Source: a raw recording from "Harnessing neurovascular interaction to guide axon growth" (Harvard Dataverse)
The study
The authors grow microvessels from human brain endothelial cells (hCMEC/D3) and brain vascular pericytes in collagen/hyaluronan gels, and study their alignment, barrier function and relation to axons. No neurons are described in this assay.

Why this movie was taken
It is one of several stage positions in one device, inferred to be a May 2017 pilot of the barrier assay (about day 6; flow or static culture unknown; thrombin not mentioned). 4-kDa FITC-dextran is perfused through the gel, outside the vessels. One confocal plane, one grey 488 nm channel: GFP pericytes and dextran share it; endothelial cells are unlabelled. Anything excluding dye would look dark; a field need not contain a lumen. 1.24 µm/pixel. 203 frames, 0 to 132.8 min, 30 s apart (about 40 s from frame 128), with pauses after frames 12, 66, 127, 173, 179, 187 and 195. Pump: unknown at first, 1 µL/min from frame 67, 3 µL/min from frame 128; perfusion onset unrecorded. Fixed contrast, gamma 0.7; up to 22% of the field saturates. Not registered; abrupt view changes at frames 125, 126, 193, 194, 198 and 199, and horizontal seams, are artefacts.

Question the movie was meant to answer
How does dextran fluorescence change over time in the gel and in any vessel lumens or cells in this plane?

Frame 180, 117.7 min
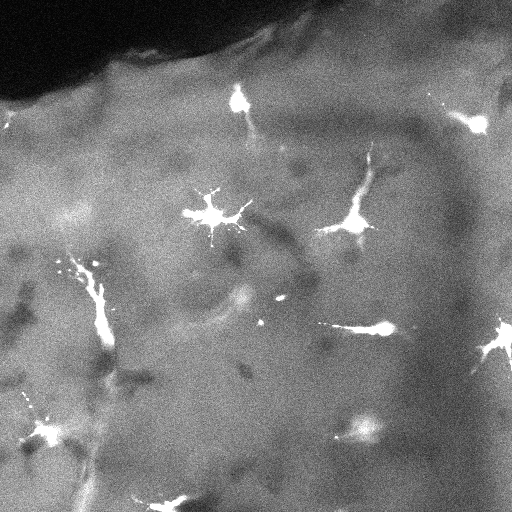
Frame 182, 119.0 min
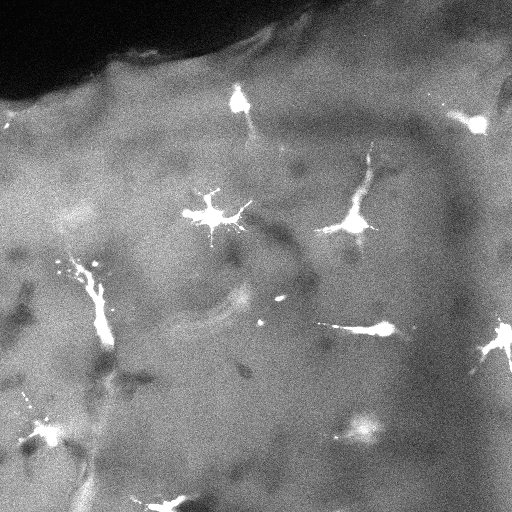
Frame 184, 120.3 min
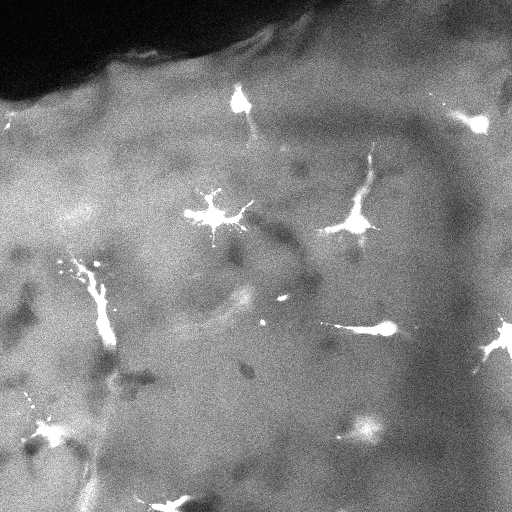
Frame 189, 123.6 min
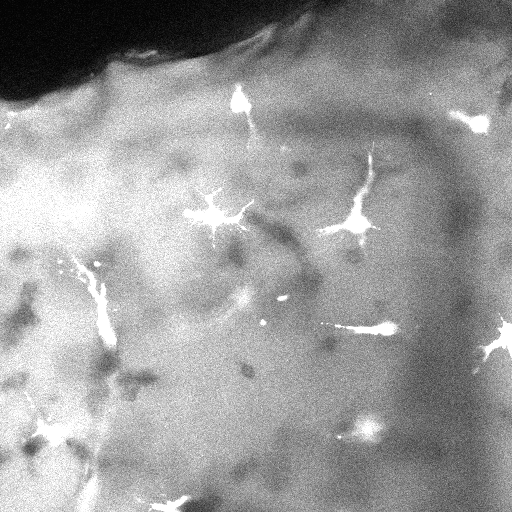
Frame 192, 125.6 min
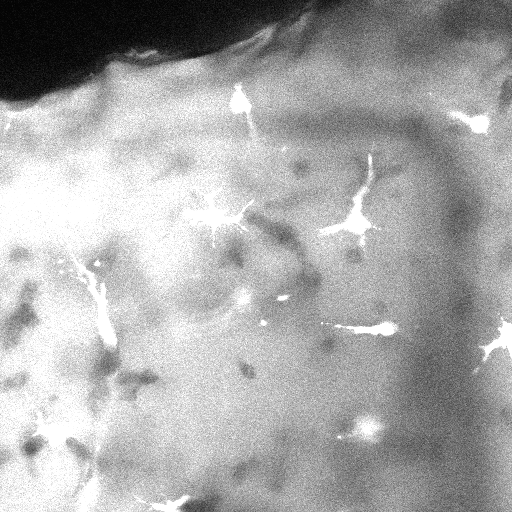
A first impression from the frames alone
Late dextran surge, more than tenfold faster, sweeping opposite to the first arrival and detached from the recorded pump step. The gel loads slowly for about 100 min, then the left side accelerates from about 117 min, the centre and right follow within minutes, and loading nearly stops by about 129-130 min. The first dextran had come from the right. The surge begins nearly 40 min after the 3 uL/min setting and appears at other positions in the device, so a shared supply change is likely: delayed arrival through tubing, a newly opened path along or through the gel, or an unrecorded intervention. The cells of this field are unlikely to be the cause.

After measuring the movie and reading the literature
Late dye surge came with a gel push
After almost two hours of slow dye loading, dye entered all four imaged places in this one device at least about ten times faster, just as the gel there was pushed sideways by a few micrometres, so a jump in fluid flow or pressure is the likely cause, although pressure was never recorded.

The surge is seen in all four fields examined, in one device; its cause was not recorded. A pump log, pressure trace and second device are missing, so the hydraulic reading is inference, about 78% likely.

For most of the recording, field 10 loads at about 3 x10^-3 units per minute, and the change to 3 uL/min on the file label does not speed it up, nor the other two fields that cover it. After the pause at 115.0-116.6 min, loading rises to about ten times or more in 4 of 4 fields, in the order 17, 12, 10, 09. In field 10 it later slows about sixfold, with the left gel saturated. The reversed direction holds in fields 10 and 09 but not in 12.

Optics do not explain it. Noise against signal is unchanged in three fields, unsaturated GFP cells do not brighten in the two fields tested, and field 10's black corner stays black.

The gel also deforms. In field 10, cells move up to 4.8 px right while the wall moves 1 px or less. A test needing no wall shows shear at frames 179-181 larger than in every control interval, in 4 of 4 fields. It appears before the dye in fields 12, 10 and 09 and in the same frame in field 17. Field 17 shears with opposite sign, as expected if it lies across the channel midline, but its position is unknown. Stronger dye merely arriving through tubing would not do this.

A simple transport fit supports flow: at a plausible diffusion coefficient, adding 4 um/s (field 10) or 2 um/s (field 09) cuts the error several-fold. The paper's culture flow was 3 um/s.

Several results cut against a tight link. The shear almost vanishes at frame 182 in all four fields while dye keeps rising in three. Field 17 recoils again at frame 192 and is pushed further after 127 min with its dye flat. A smaller opposite shear at frames 155-162 came without any dye change. With free amplitudes, unusually fast diffusion fits as well as flow. So the push marks the onset; it does not measure dye entry.

The trigger is untested: a cleared blockage or bubble, an unlogged operator action, or a new path beside the gel. Cells are not needed as a cause.

The paper text reports lumen exclusion and permeability, not this. Pressure-driven dye entry is known; the nearest paper opened is PMC8969162. What remains is a caution: in this pilot device, the nominal pump rate did not predict how the gel loaded.

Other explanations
Within the best explanation, untested triggers: operator change or manual push, bubble or blockage release (together about 63%); a new path along or through the gel (about 15%). For the path: ordered onset, shear, reversed direction in 2 of 3 fields. Against: no crack seen in the viewed frames, but one plane cannot exclude it.
1. Stronger dye arriving through tubing at constant flow: about 10%. For: about 38 min x 3 uL/min = 110 uL is a plausible tubing volume. Against: does not explain shear at onset in 4 of 4 fields.
2. Handling moves the device and gel, with dye onset by coincidence or another cause: about 7%. For: recoils and later pushes without dye change; focus jumps. Against: wall moves <1 px until frame 192; the 5-6 px rigid shift near 70 min gave no surge.
3. Diffusion alone from a newly loaded neighbouring channel: about 3%. Needs D=600-1500 um2/s in the 1D fit; out-of-plane supply was not modelled.
4. Laser, gain or focus: <1%.
5. Cells or barrier opening: about 1%. The surge is in extracellular gel and many dark bodies stay dark to the end; not measured body by body.

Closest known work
Nearest: PMC8969162 (opened, passages). Pressurised dye crosses mouse aortic wall and velocity is fitted by advection-diffusion. Same: dye time course reports interstitial flow, faster with pressure. Differs: imposed pressure, tissue, 0.2-0.4 um/s. Left as new: an unplanned step in a cell-laden gel, with embedded cells showing gel shear at its onset.
PMC7617951 (opened, passages): controlled advective-diffusive gradients in a collagen chip. Same: small pressure differences reset solute profiles. Differs: designed, steady; no gel strain in the passages read.
PMC10673418 (opened, passages): syringe-driven PDMS chips take seconds to hours to reach steady flow. Same: flow can lag the setting. Differs: no gel or dye; not a sudden step.
PMC6379421 (opened): same assay family, not reported.
PMC10539030 (abstract opening only): interstitial pressure system; a lead.

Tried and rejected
Gain (noise test), laser (GFP excess) and black-corner change rejected. Pure stage drift from whole-frame correlation rejected by local and wall-free shear. Discarded: field 10 tile 1 (mostly wall), field 09 bottom-row peak times and its last-segment slope (19.8 +/- 11.8). Border patch 'R' failed tracking.
Could processing produce it? Display gamma was undone; contrast is fixed; this is one plane without projection, so out-of-plane flow is unseen. Saturation hides the left plateau and can lower, not create, the rise. Joining files hides the exact start in the 115.0-116.6 min pause but cannot create the within-file rises. Spliced frames were left out of fits. Searches gave no direct match.

